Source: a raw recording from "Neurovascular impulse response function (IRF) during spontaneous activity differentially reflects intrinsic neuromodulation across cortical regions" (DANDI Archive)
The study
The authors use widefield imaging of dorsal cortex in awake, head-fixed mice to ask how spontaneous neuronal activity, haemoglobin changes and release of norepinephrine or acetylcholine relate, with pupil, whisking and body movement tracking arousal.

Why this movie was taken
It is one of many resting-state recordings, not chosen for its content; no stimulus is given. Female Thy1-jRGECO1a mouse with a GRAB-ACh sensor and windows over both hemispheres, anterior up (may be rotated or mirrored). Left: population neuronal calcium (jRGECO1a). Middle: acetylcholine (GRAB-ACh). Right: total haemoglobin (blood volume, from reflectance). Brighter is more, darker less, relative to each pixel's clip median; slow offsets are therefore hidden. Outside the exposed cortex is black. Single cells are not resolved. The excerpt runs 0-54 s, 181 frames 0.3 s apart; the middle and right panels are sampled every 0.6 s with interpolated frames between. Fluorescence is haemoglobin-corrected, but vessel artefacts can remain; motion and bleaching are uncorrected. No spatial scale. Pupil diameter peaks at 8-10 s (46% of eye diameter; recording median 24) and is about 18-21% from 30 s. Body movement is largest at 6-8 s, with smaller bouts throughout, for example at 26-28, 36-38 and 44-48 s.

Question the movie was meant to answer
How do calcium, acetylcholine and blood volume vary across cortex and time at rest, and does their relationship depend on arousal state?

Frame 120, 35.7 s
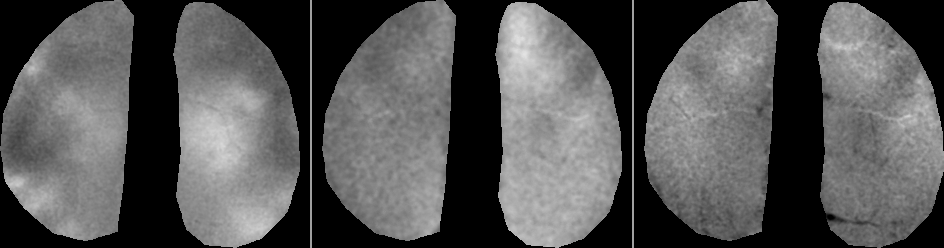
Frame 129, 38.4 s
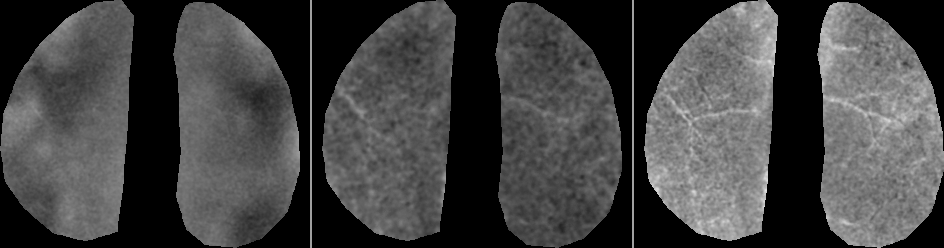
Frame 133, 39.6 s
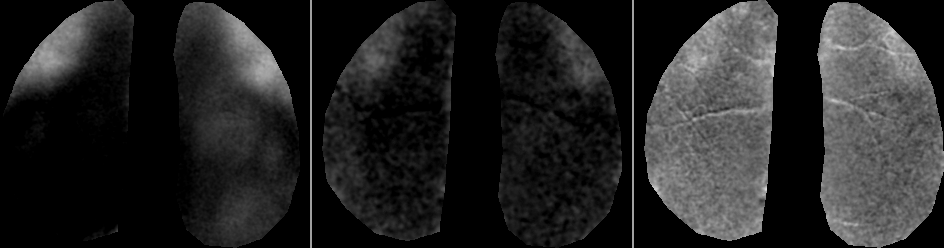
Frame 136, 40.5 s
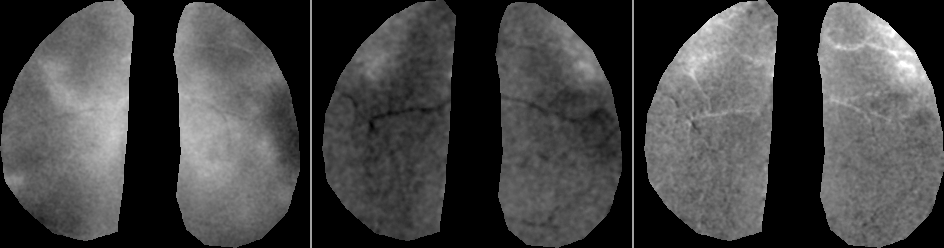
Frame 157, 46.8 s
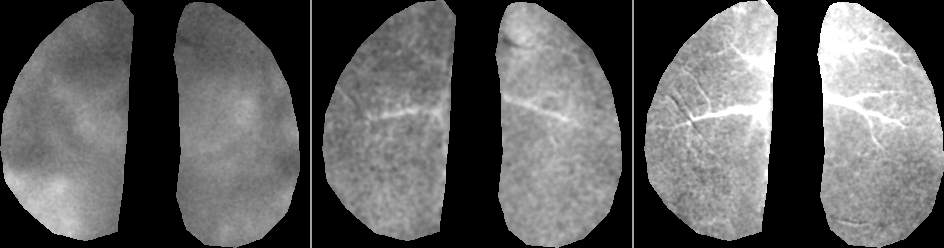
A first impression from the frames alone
Near-global calcium collapse lasting about one frame, with paired anterolateral cortex still firing and a patchy restart. Seen: by 39.6 s calcium is far below median over nearly all of the first hemisphere and much of the second, while anterolateral cortex is bright on both sides. By 39.9 s most cortex is near median, with a bright posterolateral focus in the second hemisphere and low posterolateral patches, and by 40.5 s medial cortex is high. Nothing else in the clip is as deep. The silence comes after a movement bout, with a small pupil and the deepest acetylcholine trough. Inference: a brief cortex-wide off-period, with anterolateral networks spared or driving it and a regional rebound. The fast fall and recovery are demanding for a calcium indicator, so an optical fault must be excluded first. The spared anterolateral sites and unequal hemispheres argue against simple lamp flicker.

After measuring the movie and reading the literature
Brief cortex-wide calcium dips recur in resting mice
In a resting mouse, neuronal calcium dropped over three quarters of the visible cortex in one sampled frame while two small front-side patches stayed above their usual level; broad brief dips also appear in all five other recordings opened, which suggests ordinary resting activity more than a camera fault, though no recording of nerve firing was available to prove it.

Raw light levels, full-rate frames and electrical recordings were not available, so a lamp fault at this frame and true neuronal silence both remain directly untested.

The dip itself is there. At frame 133 three quarters of the cortex lies more than 3% below its median, the lowest mean of the clip in both hemispheres, while two small anterolateral foci stay above median. A larger anterolateral box is only near median, and the foci were fading. The left side is clipped to black over 58% of its area, which exaggerates the asymmetry. Because values are relative to a clip median, 'low' does not mean silent; and taking every third frame makes any short event look like a single frame.

Evidence on a fault is mixed. The system lights one LED per exposure, so normal haemoglobin and acetylcholine prove little. In the unclipped hemisphere medial cortex recovered one frame later and posterior cortex did not. The dip is more uneven than 91% and 81% of simulated uniform dips in the two hemispheres, suggestive only, and a component fit accepts a uniform offset. Vessel motion is not seen, with an injected control detected.

Repetition favours biology. Broad dips covering 41-85% of pixels occur in 5 of 5 other movies, though 4 of 5 under two stricter measures, and only 2 of 5 are as broad as this one. Their extent exceeds that of independently shifted regions in 6 of 6 clips, although shared lamp noise would do so too. Some are confined to part of the cortex, unlike a lamp dip. The indicator is fast enough. I favour a widespread low-activity phase of resting dynamics at about 70%.

The rest of the interpretation fares worse. No rebound beyond chance appears in any of 6 clips. Other dips occur at ordinary acetylcholine levels. Dark fraction declines with movement and pupil over clips, but at the deepest frame each was below its clip median in only 3 of 6. Anterolateral cortex was at or above median on both sides in 3 of 10 two-hemisphere events and clearly low in 6, so a spared or driving network is not supported. A later anterolateral blood-volume rise fits real local activity here.

The nearest paper opened, PMC5444901, describes alternating active and silent cortical states in quiet wakefulness. What is added is one wide map of a brief dip with uneven recovery. The source paper could not be found.

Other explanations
1. One-frame 565 nm lamp or exposure fault (about 20%). LEDs fire one per camera frame, so normal haemoglobin and ACh do not exclude it. Against: uneven depth and region-specific recovery, and partial dips elsewhere. For: one sample, near-global, and the offset fit and injection test do not exclude it. Partial dips in other clips do not prove that this frame is free of a fault.

2. Motion or focus (under 5%). At frame 133 correlation with the vessel pattern is 0.01 and with its horizontal and vertical gradients 0.03 and -0.06, all ordinary for the clip. Injecting a vessel pattern of 0.05% dF/F gives 0.19, so the test is sensitive to vessel pattern; no real motion frame was available as control. Movement is low in that bin (4.8 mV, clip median 9.5).

3. Haemoglobin correction spike (under 5%). No haemoglobin step or vessel shape.

4. Display scaling, median subtraction or excerpting. Clipping exaggerates left-right contrast and hides true depth. Median subtraction means 'low' is relative to a clip median raised by active periods, so absolute silence is not shown. Sampling every third frame makes a short event look like a single frame. Smoothing and scaling cannot create a one-frame drop. Interpolation affects only ACh and haemoglobin; frame 133 is a sampled frame there.

5. Anterolateral network drives the silence. Unsupported: activity began about 0.9 s earlier, was fading, and 6 of 10 two-hemisphere events have low anterolateral cortex.

6. Sleep intrusion rather than quiet wakefulness. Not testable without EEG or muscle tone.

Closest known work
NEAREST: PMC5444901 (opened in passages). Describes large-scale alternation of active and silent cortical states in quiet wakefulness, with frequent up-down transitions by patch clamp in awake mice. Same: brief low-activity phases in resting mice. Differs: single cells. Left as new here: only a wide calcium map of one event with uneven recovery.

PMC5401891 (opened in passages): voltage imaging of global slow waves over one or two hemispheres from barbiturate anaesthesia to awakening. Differs: classifies active waves, not dips at rest.

PMC5648115 (opened in passages): delta-band GCaMP6 maps in anaesthetised and awake mice, discussing up and down states. Differs: averaged connectivity, no single events.

PMC7758730 (opened in passages): widefield low-frequency (3-6 Hz) power is higher when the pupil is small. Differs: task data.

PMC7758068 (opened; abstract and references returned): head-fixed mice often fall asleep. Differs: haemodynamics, no mesoscale calcium in the text read.

PMC4686423 (not opened, abstract only): slow waves with neuronal silence at low arousal are locally regulated.

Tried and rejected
The first V-dip count compared with the higher neighbour; redone, first version not used. An earlier statement that bilateral anterolateral sparing occurs elsewhere only in the same mouse was based on selected frames; measuring all events corrected it. Principal-component offset fits did not separate lamp from biology. Uniform-dip injection was suggestive only. Specific rebound: not found in 0 of 6 clips beyond chance. ACh link: not consistent. Motion test relies on an injected control because no calcium frame correlates above 0.13 with vessels. Kinetic implausibility rejected.

